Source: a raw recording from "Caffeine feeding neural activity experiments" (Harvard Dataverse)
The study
Five starved, tethered female Drosophila were imaged in 4-min trials before, during and after drinking sucrose alone (one fly), or sucrose with 8 mg/ml (one) or 40 mg/ml caffeine (three). Controls are pre-feeding trials and the sucrose-only fly; trials of one fly are repeated measures.

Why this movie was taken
It is a post-feeding trial of high-caffeine fly 3 (starved 21-23 h), on an air-supported ball, starting 14.2 min after the start of the 4-min trial in which it was fed 40 mg/ml caffeine + 8 mg/ml sucrose. No feeding is stated during this movie. Top left: two-photon cross-section of the cervical connective, dorsal up (inferred); axons appear as ellipses, paired giant fibres at the dorsal midline. All neurons express GCaMP6f (green, calcium) and tdTomato (magenta, anatomy); not motion-corrected; 0.48 µm/px across. Top right: motion-corrected GCaMP dF/F (black 0 or less, blue 40%, red 100%, orange 200%, yellow 300%, white 400% or more); F0 comes from this trial's dim frames; background masked; residual motion can mimic signal, mainly at edges. Bottom: synchronised side camera, head right, time-averaged, so steps are not resolved. 243 frames, 0.986 s each, 0-239.5 s; each averages 16 scans.

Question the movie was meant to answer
What do calcium signals across the connective, and the fly's behaviour, look like in this post-feeding trial, and do they change together?

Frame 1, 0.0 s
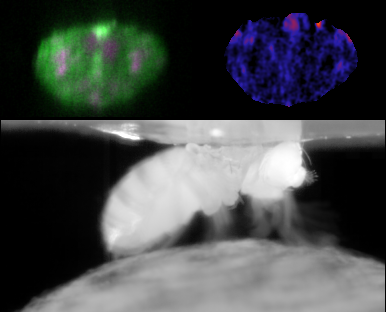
The cervical connective is the fly's neck cable: descending axons carry commands from the brain to the leg, wing and abdominal circuits of the ventral nerve cord, and ascending axons report body state back. Spikes open voltage-gated calcium channels, so GCaMP6f follows axonal activity over roughly a second, while tdTomato marks anatomy regardless of firing. The paired giant fibres, which drive escape, are probably the two large, uniform, GCaMP-poor profiles beside the dorsal midline. Caffeine blocks adenosine receptors and phosphodiesterases, and at high doses can release calcium from ryanodine-sensitive stores. In flies, its wake-promoting action does not need the one known adenosine receptor (PMC4751479). The trial asks whether this drug load changes connective activity and whether behaviour changes with it.

At the start, the whole connective is mildly raised, by about 20% on average, with little of it above 40%. A compact dorsal midline structure, bright in GCaMP, reaches about 70-100%. The tissue is blurred and the rim has hot spots, so motion may contribute. The fly is active: its legs, especially the forelegs, blur within a single averaged frame and the ball's texture is smeared, which fits walking or vigorous leg movement. Its abdomen is large and rounded, probably partly from the meal: its side profile is about a tenth larger than in two unfed trials of this fly at a similar posture.

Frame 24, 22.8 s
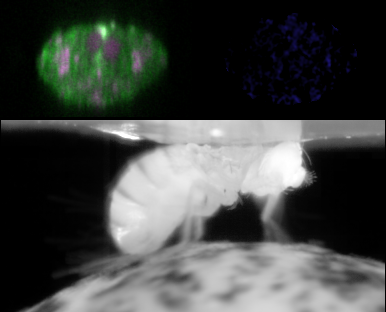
Separate axon groups switch on at different moments as the fly alternates pauses with leg movement, before the connective falls quiet. From about 1 to 4 s the fly pauses with its forelegs fanning, and only the margins and a brief lateral dorsal profile respond. As the legs and ball blur at about 6-9 s, a small pair of axons ventral of centre and profiles on both flanks rise together to about 50-80%, often with a foreleg folded up beneath the head. At 10.9 s, with the fly planted again, dorsal axons on both sides jump to about 75-160% and brighten as beads in raw GCaMP. The proboscis lowers a second later, and movement resumes within about two seconds. In recordings restricted to descending neurons, walking cells were spread through the dorsal connective, whereas head-grooming cells formed lateral and medial-ventral pairs (PMC9605690). The central and flank axons could therefore be foreleg or grooming commands, though all neurons are labelled here.

From about 19 to 22.8 s dF/F is minimal while the ball still moves, so leg movement alone does not hold these signals on. The dorsal midline structure stays bright in GCaMP yet falls close to baseline, so much of its brightness is resting signal. The probable giant fibres show no clear rise.

By 22.8 s, faint streaks behind the curled abdomen suggest sweeping hindlegs, perhaps grooming or kicking. Quiet axons this soon after feeding argue against a sustained calcium rise from caffeine, although F0 from this trial would hide a constant elevation.

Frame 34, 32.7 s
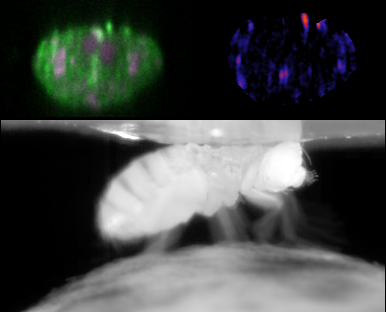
A restricted set of axons becomes active as the fly moves from foreleg sweeping to vigorous whole-leg movement. The thin dorsal profile beside the bright midline structure rises briefly to about 100% at 23.8 s, just before the fly stops. At about 25 s the forelegs fan out ahead of the head, perhaps in grooming or reaching, while the ball is at first nearly still; only the lateral margins then rise, weakly, on both sides. At 27.7-29.7 s the proboscis is partly lowered with dF/F minimal.

By 32.7 s all visible legs and the ball are smeared, and the abdomen has lifted from its lowered, extended position. Calcium now reaches about 130% in the thin dorsal profile, with a small pair ventral of centre and patches along both flanks.

The dorsal profile also brightens in raw GCaMP, and the central pair was already faintly raised at 30.7 s, favouring real activity; the rim patches are less secure. These axons may carry leg-movement or posture signals, but ball motion alone is insufficient: at 27.7 s it moves while dF/F stays low. The probable giant fibres remain quiet. This selective, intermittent pattern fits behavioural recruitment better than a uniform caffeine-driven calcium rise.

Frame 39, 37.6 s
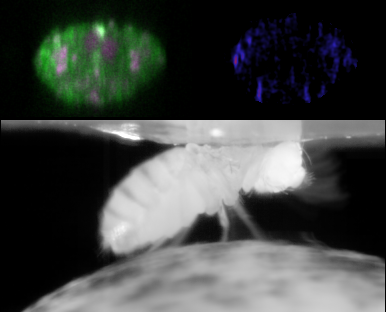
The axons recruited during the whole-leg bout fall quiet as soon as it ends, although the fly keeps moving its forelegs and extends its proboscis. By 33.6 s the middle and hind legs are planted on a nearly still ball, the forelegs sweep ahead of the head and the proboscis hangs lowered beneath it, blurred by its own movement. The thin dorsal profile and the central pair lose most of their signal in about a second, and by 34.6 s the connective is near its minimum. This speed suits GCaMP6f decaying after a brief burst of spikes, and the dorsal profile also dims in raw GCaMP.

Foreleg sweeping and proboscis extension therefore need little detectable connective activity here. In flies, local leg circuits can sustain rhythmic movements, and proboscis motor neurons lie in the brain. At 35.6 s one dorsolateral profile reaches about 100% without its partners; it is brief and could be motion.

By 37.6 s the forelegs are raised before the head and the ball turns again, yet only weak flank and ventral signals return, mostly under about 40%. The middle legs blur little, so the ball may be drifting partly passively. The probable giant fibres remain quiet.

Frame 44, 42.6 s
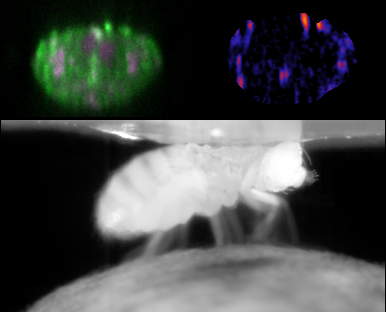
Two sets of axons switch on in sequence: a dorsal group first, then flank and central axons as whole-leg movement resumes. At 38.6 s the connective is near its minimum while the forelegs sweep. By 39.6 s, with the other legs planted on a still ball, the abdomen lowered and extended, and the proboscis out, dorsal profiles on both sides and beside the midline jump to roughly 130-200%. They also brighten as discrete beads in raw GCaMP and persist, favouring real activity despite their place at the rim.

At 40.6 s the abdomen and legs begin to move while the proboscis is still out. By 41.6-42.6 s the legs and ball are smeared and the abdomen lifts; the central pair and both flanks rise to about 50-80%, one lateral dorsal profile fades, and that beside the midline stays strong. A foreleg is folded up beneath the head at this point.

The central pair again comes with whole-leg and foreleg movement, whereas the dorsal set is active before it, as at 10.9 s. A preparatory or postural role is possible for the dorsal set. So is a link to proboscis extension, although extension at 33.6-34.6 s came without these axons. The probable giant fibres stay quiet.

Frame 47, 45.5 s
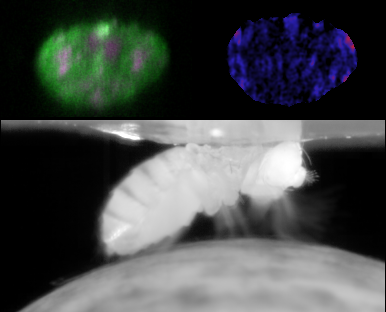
The recruited axons quieten while the legs are still moving, so leg movement alone does not hold this pattern on. The dorsal profile beside the midline stays near 100-150% at 43.5 s, then falls below about 40% by 45.5 s. This fits GCaMP6f decaying over a second or two once spiking slows. The flanks and the central pair also weaken, though the pair partly returns at 44.5 s, again with a foreleg folded beneath the head. Tissue motion smears the axons at 43.5 and 45.5 s, so its flicker and the diffuse low signal at the end are uncertain.

Meanwhile the abdomen lowers and straightens toward the ball, the forelegs begin fanning ahead of the head, and the middle legs and ball still blur. The central pair was strong with the abdomen lifted at 32.7 and 42.6 s, so it may follow abdominal posture, the foreleg position or effort as much as stepping. The dorsal profile fits neither simply: it switched on while the abdomen was lowered and extended, and stayed on through the lift. The probable giant fibres stay quiet, and nothing here suggests a sustained caffeine-driven rise.

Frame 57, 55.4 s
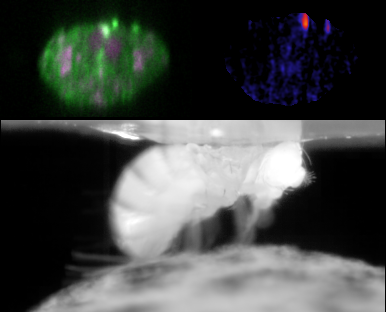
The dorsal axons switch on again during a pause, then separate into subsets as the fly moves. At 47.5 s, with the middle legs planted on a still ball, the abdomen extended, the proboscis lowered and the forelegs fanning, profiles on both sides and beside the midline reach about 60-120% while the rest stays near baseline. This repeats the 39.6 s pattern, strengthening a postural or preparatory role over walking drive. Foreleg sweeping with the proboscis out lacked dorsal activity at 34.6 s, so the pose alone is not enough.

As stepping resumes, the lateral profiles fade by 50.5 s, but the one beside the midline persists until about 52.5 s, so these axons probably carry separable signals. The central pair and flanks rise at 51.5 s as the abdomen swings up with a foreleg folded beneath the head, then weaken at 52.5 s although the abdomen is still raised. The pair therefore marks the start of this movement better than the lifted posture.

By 55.4 s the hindlegs sweep behind a steeply curled abdomen, perhaps grooming or kicking. The midline-adjacent profile returns to about 150%, with a weaker lateral partner, but similar sweeping at 22.8 s lacked them. The probable giant fibres remain quiet.

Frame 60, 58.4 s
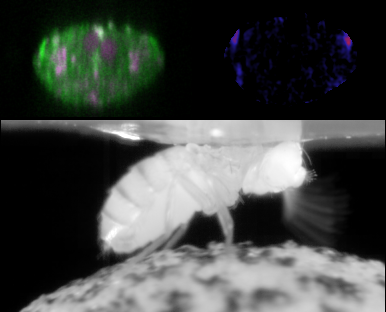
Activity passes from the dorsal midline-adjacent axon profile to the two lateral margins as the fly goes from whole-leg movement to a planted stance with foreleg sweeping. At 56.4 s the legs and ball still blur, and the dorsal profile holds near 100-150%. By 57.4 s the abdomen uncurls backward and the legs begin to plant; the profile weakens while the flanks rise faintly. At 58.4 s it is near baseline, consistent with GCaMP6f decay after spiking stops.

The lateral margins now approach 100% on both sides and brighten in raw GCaMP. A simple sideways shift should not raise both edges, so activity is likely, though tissue deformation remains possible. They also rose weakly near 25 s, during similar foreleg fanning, so they may carry foreleg or resting signals; in other flies, some descending neurons active at rest lie at the connective's lateral extremities (PMC9605690). The quiet sweeping at 34.6 s shows the link is not fixed.

This pause lacks dorsal activity, although the abdomen is extended and the forelegs fan just as at 47.5 s, so that posture does not by itself recruit those axons. The probable giant fibres stay quiet.

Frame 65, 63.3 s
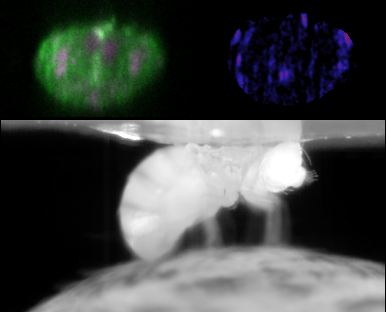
The central axon pair and the flanks become active as whole-leg movement resumes, without the strong dorsal recruitment that accompanied earlier bouts. At 59.4 s the fly plants a foreleg and extends its proboscis on a still ball, and the lateral margins fade, consistent with a link to foreleg sweeping. The dorsal set stays silent, so proboscis extension alone does not recruit it. At 60.4 s the abdomen curls down, the hindlegs appear to sweep behind it and the ball spins, yet the connective is near its minimum. By 61.4 s all visible legs blur, a foreleg is folded beneath the head and the central pair reaches nearly 100%. The roughly one-second delay could reflect GCaMP6f's rise, or recruitment by particular leg movements rather than ball motion.

The pair weakens only moderately at 62.3 s as the abdomen lifts and is much the same at 63.3 s with the abdomen curled down. It therefore ignores abdominal posture here, which favours leg drive, foreleg use or effort. The small dorsal midline spot at 63.3 s coincides with smeared tissue, so it could be motion. The probable giant fibres stay quiet.

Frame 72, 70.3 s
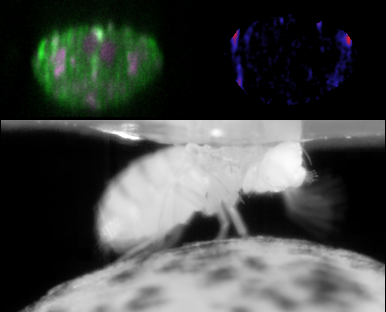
The connective repeats the handover seen at 56-58 s: dorsal axons are briefly active, then the lateral margins take over as the fly changes from leg movement to a planted stance with foreleg sweeping. From 64.3 to 67.3 s the legs and ball still blur, yet the central pair fades and dF/F falls near its minimum, so continued leg movement again does not sustain these axons.

At 68.3 s, with the abdomen curled and hindlegs stretched behind it as the ball slows, the dorsal midline-adjacent profile reaches about 150%, with a weaker lateral partner. It fades over the next two seconds as the abdomen uncurls. By 70.3 s the middle legs are planted, the forelegs fan before the head, and both margins reach about 100%, with one flank clearly brighter in raw GCaMP.

This recurrence strengthens a link between the margins and foreleg sweeping with an extended abdomen, though the same posture could also deform the tissue repeatably. The dorsal profile may mark the preceding transition. The probable giant fibres stay quiet.

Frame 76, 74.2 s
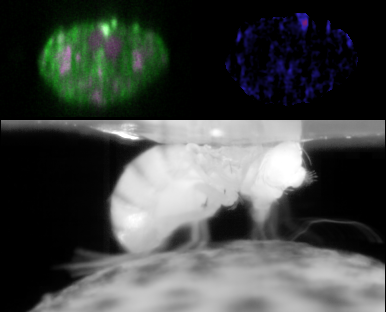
The connective hands activity from its lateral margins back to the dorsal midline-adjacent profile as the fly goes from a planted stance through whole-leg movement to a curled posture. At 71.3 s the margins weaken although the forelegs still fan and the abdomen stays extended. They return near 100% at 72.2-73.2 s, with a small lateral dorsal profile, as the legs and ball blur. The earlier link between the margins and foreleg sweeping is therefore weakened. Tissue blur at 72.2 s also keeps deformation possible there.

The interior rises only faintly and diffusely at 73.2 s, with no distinct central pair, so whole-leg movement does not always recruit those axons.

By 74.2 s the margins fade, the abdomen curls down with hindlegs stretched behind, and the dorsal profile reaches about 100%. This repeats 55.4 and 68.3 s, supporting a role in abdominal or hindleg posture, probably as command or feedback, although similar behaviour at 60.4 s lacked it. The probable giant fibres stay quiet.

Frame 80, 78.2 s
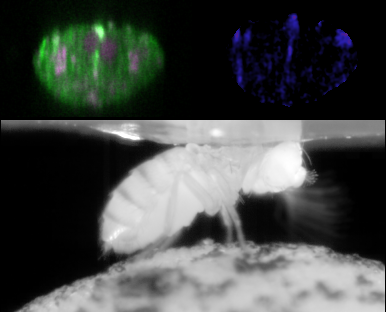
The connective again hands activity from the dorsal midline-adjacent axon profile to the lateral margins, now for the third time after 56-58 and 68-70 s. The profile rises to about 200% at 75.2 s, with a weaker lateral partner, while the abdomen is fully curled and the legs and ball blur. It stays high at 76.2 s as the abdomen begins to uncurl, then falls below about 50% by 77.2 s, once the abdomen is extended. Spiking therefore probably stops around the uncurling, which supports a link to holding or releasing the curl.

The margins reach about 50-100% at 77.2 s while the legs and ball still blur, before the fly plants its legs and fans its forelegs at 78.2 s. Abdominal extension now matches their onset better than a planted stance, though it could also deform the connective. At 78.2 s one flank and a thin midline streak, at about 40%, brighten in raw GCaMP, favouring some real activity. The probable giant fibres stay quiet.

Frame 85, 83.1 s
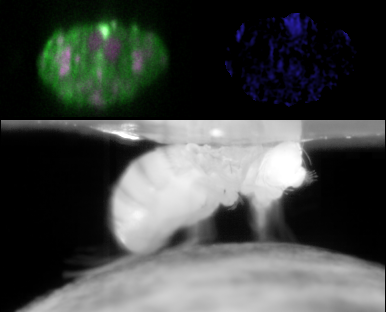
The central axons switch on as the fly leaves its planted stance for whole-leg movement, then fade within about two seconds while the legs keep moving. At 79.2 s the lateral margins still reach about 50-100% as the forelegs fan. At 80.2 s the proboscis is lowered and blurred beneath the head while the forelegs still sweep, and the connective falls near its minimum, although the abdomen stays extended. At 81.2 s the legs and ball blur, a foreleg is folded beneath the head, the central pair reaches about 75% and both margins rise again. This repeats 61.4 s and fits a transient tied to the start of leg drive or to that foreleg movement.

The margins strengthen through 82.1 s, joined by a lateral dorsal profile, as the abdomen begins curling. This weakens the earlier match between margins and abdominal extension.

By 83.1 s the abdomen is strongly curled with hindlegs sweeping behind, yet the dorsal midline rises only diffusely to about 40%, possibly partly from tissue displacement. As at 60.4 s, this behaviour does not reliably recruit the dorsal profile strongly. The probable giant fibres stay quiet.

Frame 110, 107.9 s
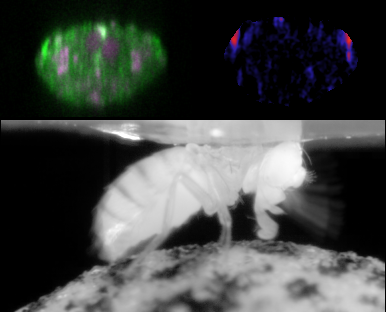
The dorsal profile beside the midline pulses on and off through sustained, curled leg movement, and a broader dorsal burst comes before the fly stops. The abdomen is tightly curled from about 83 s with legs and ball blurred. The profile reaches about 150% at about 85 s with a strong lateral partner, is near baseline at 88-91 s, and returns in short pulses of about 90% at 92.0 and 98.0 s. Neither the curl nor leg drive therefore sets this signal; it may report something intermittent, such as effort or an upcoming change. The central pair adds brief rises at 86.1 and 93.0 s, with a foreleg folded beneath the head.

At 100.0 s the abdomen is lifted and all visible legs blur, while central axons, flanks and dorsal profiles are active together. At 102.9 s, in renewed curl and movement, dorsal profiles on both sides and beside the midline reach about 160-180%. That bilateral set can thus fire outside pauses; it decays over about two seconds.

At 107.9 s the fly is planted on a still ball, abdomen extended, forelegs fanning and proboscis fully extended; both margins reach about 100% and brighten in raw GCaMP. Feeding is not stated here, so this extension is probably spontaneous. Posture could still deform the tissue. The probable giant fibres stay quiet.

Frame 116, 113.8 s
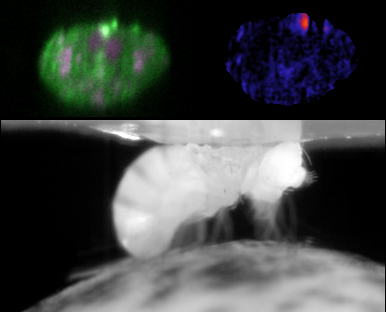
The dorsal axons on both sides switch on just before the fly leaves its planted stance, and the central axons follow once whole-leg movement is under way. At 108.9 s the margins stay near 100-150% while the forelegs fan and the proboscis pumps in and out. At 109.9 s, with the other legs planted on a sharp, nearly still ball, dorsal profiles jump to about 170-260% and stand out as beads in raw GCaMP, favouring real activity. Legs and ball blur a second later. As at 39.6 and 47.5 s, the dorsal activity precedes stepping with the abdomen extended and the proboscis moving. A preparatory role gains support, but a proboscis-related signal fits these moments too; the extension at 59.4 s without dorsal activity counts against a simple one.

The dorsal set weakens at 110.8 s. The central pair rises at 111.8 s as the abdomen lifts and is largely lost by 112.8 s, again a brief transient early in leg drive. At 113.8 s the abdomen curls and the midline-adjacent profile returns to about 130%, with a weak lateral partner, so this axon may contribute to more than one transition. The probable giant fibres stay quiet.

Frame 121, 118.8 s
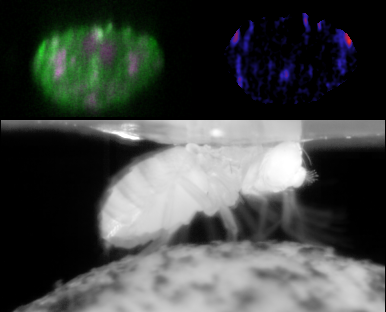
The fly's lateral-margin axons become active again as it settles, but this time they follow a failed or interrupted pause. At 114.8 s the abdomen uncurls while the legs and ball still blur. The central pair and the dorsal midline-adjacent profile reach about 80-100%, and the flanks rise more weakly, with a foreleg sharply folded beneath the head. The central axons therefore are not limited to the start of leg drive; they may mark a change in movement or this foreleg posture.

By 115.8 s the abdomen is extended and the forelegs fan, but the middle legs still blur and the margins are only partly raised, one to about 50%. The fly then curls and moves its legs again at 116.8 s with the connective near its minimum, another curl without dorsal recruitment.

At 117.8 s the forelegs fan and a middle leg plants while the abdomen is still partly curled, and both margins rise. They reach about 65-105% at 118.8 s as the abdomen extends on a nearly still ball, and one is distinctly bright in raw GCaMP. The weaker signal at 115.8 s suggests that extension and fanning alone do not set its strength, favouring a settling-related state over simple posture-driven deformation. The probable giant fibres stay quiet.

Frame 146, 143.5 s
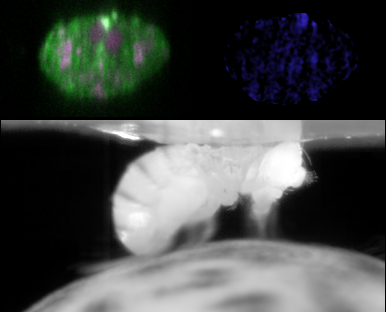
The fly finishes its pause, then keeps moving while one dorsal axon profile pulses repeatedly. At 119.8 s the fly is fully planted, forelegs fanning and proboscis lowered, and both margins are still strong, as at 107.9 s. With the abdomen curled and the legs and ball blurred, the dorsal midline-adjacent profile then reaches about 130% at 122.7 s and 170% at 124.7 s. It falls near baseline by 128-130 s and returns to about 120-140% at 131.6-132.6 s. Its pulses last a second or two within nearly constant behaviour, so neither the curl nor leg drive sustains it.

The fly pauses again at about 137.6-138.6 s, abdomen extended and forelegs fanning, with the margins weak. At 139.5 s, as the ball begins to move, dorsal axons on both sides reach about 110-200%, with beads in raw GCaMP, and whole-leg movement follows at 140.5 s. This repeats 39.6, 47.5 and 109.9 s, supporting a link to leaving a pause. The weak margins here also make simple deformation by abdominal extension less likely as their cause.

By 143.5 s the curl and leg blur return with only diffuse activity, mostly under 40%. The probable giant fibres stay quiet, and no sustained rise suggests a growing caffeine effect.

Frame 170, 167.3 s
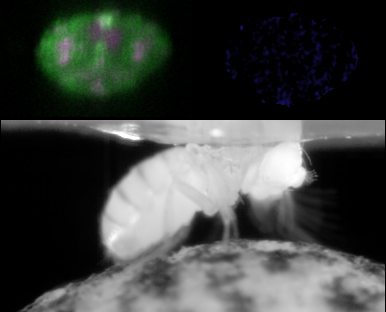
The fly stops twice in this interval: its lateral margins respond as it settles into the first pause but not the second. The dorsal midline-adjacent profile reaches about 140% at 145.5 s with the abdomen curled and hindlegs stretched behind. From 147.5 to 149.4 s the abdomen extends and the legs begin to plant; much of the connective rises weakly and both margins reach about 60-85%. By 151.4 s, with the middle legs planted, the forelegs fanning and the proboscis lowered, the margins are faint. Their signal therefore seems to mark settling more than the settled stance, though tissue blur during the settling leaves motion possible.

As the fly leaves the pause at 153.4 s the central pair and flanks rise, repeating earlier departures. Curling then brings the dorsal profile to about 100-130% at 155.4-156.4 s. It is off by 157.4 s, pulses again to about 150% at 159.3 s and stays low through 163.3 s in nearly the same posture, an intermittent signal.

At 167.3 s the fly is planted again, forelegs fanning, and the connective is near its minimum, although tissue blur could hide small signals. A pause therefore does not require margin activity. The probable giant fibres stay quiet.

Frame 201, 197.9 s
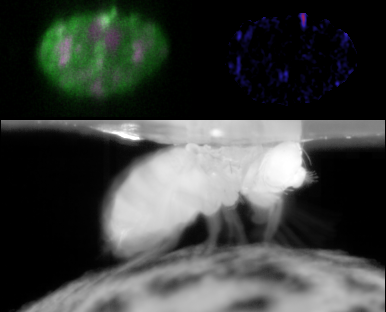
The dorsal axons on both sides fire their strongest burst of the trial while the fly stands still. In the first pause the proboscis is fully extended at 170.2-171.2 s, and both margins reach about 80% at 171.2 s. As the proboscis withdraws at 172.2 s, dorsal axons on both sides reach about 75-150% with the margins still active, so these groups can overlap. They fade as the proboscis extends again, and the connective is quiet by 176 s. The central pair and flanks rise at 177.2 s as the legs and ball blur with a foreleg folded beneath the head.

The fly stops again at about 181 s. At 184.1 s, planted on a still ball with forelegs fanning, the dorsal set jumps within a second to nearly 400% on one side and about 240% on the other, with vivid beads in raw GCaMP and unchanged tdTomato. The proboscis lowers at 185.1 s, movement begins at 186.1 s and the central pair rises at 187.1 s as the set decays. A preparatory role gains support; a proboscis-linked one remains possible.

At 189-191 s, curled with hindlegs stretched behind, the midline-adjacent profile reaches about 120-170%. A longer pause from about 193 to 197 s brings almost no activity, so pausing and leaving a pause do not require these axons. The probable giant fibres stay quiet, with no sustained rise across the connective.

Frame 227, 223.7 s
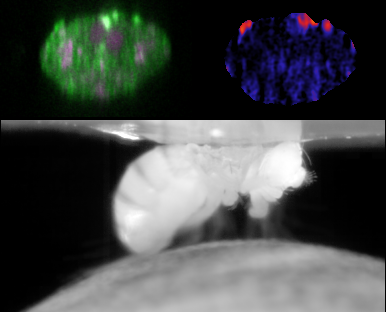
The fly's dorsal midline-adjacent profile is strongest when its abdomen curls down, while a full pause leaves the connective quiet. The profile reaches about 140% at 201.9 s, 110-160% at 210.8-211.8 s and 100% at 223.7 s, each time curled, with beads in raw GCaMP, and is weak with the abdomen extended at 204-207 and 214.8 s. This supports a link to the curl or the effort around it, but earlier curls lacked it. The central pair and flanks rise together with leg movement at 198.9 and 207.8-208.8 s.

From 215.8 to 217.7 s the fly stops on a still ball, abdomen extended and forelegs fanning, and both the dorsal set and the margins stay low. Dorsal profiles on both sides rise to about 75-100% at 219.7 s, only after the ball is moving, so they did not precede this departure.

By 223.7 s the legs and ball are almost completely blurred and the proboscis protrudes. Dorsal axons on both sides reach about 100-130% and the interior rises diffusely, mostly to 40% or less, perhaps through broader movement-related recruitment, although tissue motion could contribute.

The bright dorsal midline structure flickers, at most about 60-80%, without a steady rise. The probable giant fibres stay quiet.

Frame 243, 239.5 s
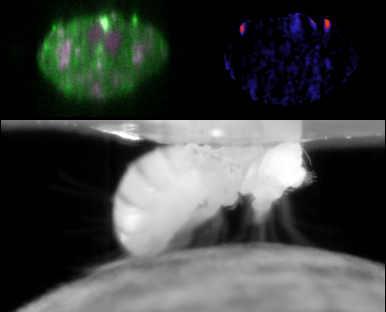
The dorsal axons fire one more bilateral burst and then act as separable groups as the trial ends, with leg movement continuing. At 224.7-225.7 s, abdomen curled and proboscis protruding, the dorsal set peaks at about 140-180% and the connective averages about 18%, some three times its usual level; vigorous movement and tissue motion may add to the diffuse part. By 226.6 s the set has fallen although the curl persists, and the central pair rises to about 60%. The axon groups are low at 231.6 s. At 233.6 s the abdomen lifts with all legs blurred, and the central pair and flanks return. At 236.5 s the hindlegs stretch behind a curled abdomen and the midline-adjacent profile reaches about 160%, brightening in raw GCaMP as at 68.3 s in a similar pose, so hindleg or abdominal effort remains plausible. By 239.5 s it has faded, while a dorsolateral pair reaches about 100-125% as the legs and ball blur.

Overall, the central pair and flanks come only with leg movement, and the other groups follow pauses, settling and curling more loosely. The probable giant fibres never clearly respond. The connective-wide level rises modestly near the end but returns, so no progressive rise appears; this trial alone cannot isolate caffeine's effect.

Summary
The cervical connective carries descending commands to the body's motor circuits and ascending reports back, and GCaMP6f shows when its axons fire. In this fly, small axon groups switched on for a second or a few while most of the cross-section stayed near baseline. Dorsal axons on both sides fired about eleven times, mostly in pauses (10.9, 39.6, 47.5, 109.9, 172.2, 184.1 s); the largest, at 184.1 s, reached nearly 400%. The central pair rose together with the flanks and only during leg movement, often with a foreleg folded beneath the head (8.9, 32.7, 42.6, 61.4, 81.2, 177.2 s), but often faded while the legs kept moving. The profile beside the dorsal midline pulsed mostly with a curled abdomen (68.3, 75.2, 85, 124.7, 236.5 s), though not at 88-91 s. The lateral margins rose as the fly settled, extended its abdomen and fanned its forelegs (58.4, 70.3, 107.9, 118.8, 149 s), but not at 167.3, 193-197 or 215.8-217.7 s. The proboscis extended during many pauses, fully at 107.9 and 170.2 s. The trial ended with a dorsolateral pair active at 239.5 s. The probable giant fibres never clearly rose.

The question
Partly answered. The connective shows brief, localised, often bilateral signals, and the fly alternates leg movement, abdominal curling and short pauses with proboscis extension. The central pair and flanks follow leg movement consistently: none of the still-ball frames showed them above 40%. The dorsal and marginal groups change with behaviour only loosely: the dorsal set preceded movement after about a third of the pauses. One-second averaging hides steps, and rim signals may include motion. No sustained connective-wide rise appeared, apart from a brief threefold rise near 225 s, but F0 from this trial would hide a constant elevation. Two unfed trials of this fly already show the same axon groups, and the curl. In the fed trial the ball was still for 14% of the time, against 28-31% unfed, and the midline-adjacent profile pulsed more often (27 times against 9-12). With one fly, later timing, a meal and no sucrose-only comparison made here, caffeine cannot be called the cause.

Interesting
1. Dorsal axons on both sides fired while the other legs were still planted (10.9, 39.6, 47.5, 109.9, 184.1 s), one to three seconds before movement. In recordings of descending neurons alone, walking cells are spread through the dorsal connective (PMC9605690), so these may help trigger leaving a pause. Proboscis movement accompanied or followed these bursts, so it could be the real correlate. Confidence is high that the activity is real, low for its role. Test by aligning all pause ends and proboscis extensions in every trial, then activating or silencing candidate descending neurons.

2. The central pair and flanks rose as one unit (correlation 0.91; 0.92-0.95 in unfed trials). Their layout resembles the lateral and medial-ventral head-grooming pairs described elsewhere (PMC9605690), and the folded foreleg would fit, but grooming is not resolved here. The margins could likewise be rest-active axons, which that study found at the lateral extremities. Confidence is moderate for the co-activity, low for identity. Test with fast multi-camera video and imaging of descending or ascending lines alone, with tdTomato-ratio correction.

3. The abdomen curled repeatedly, sometimes with the hindlegs stretched behind, and did so before feeding too, so the meal is not required. It might be grooming, bracing or egg-laying-like probing. Confidence is low. Test with fast video, comparison with sucrose-only and virgin flies, and silencing of egg-laying descending neurons.

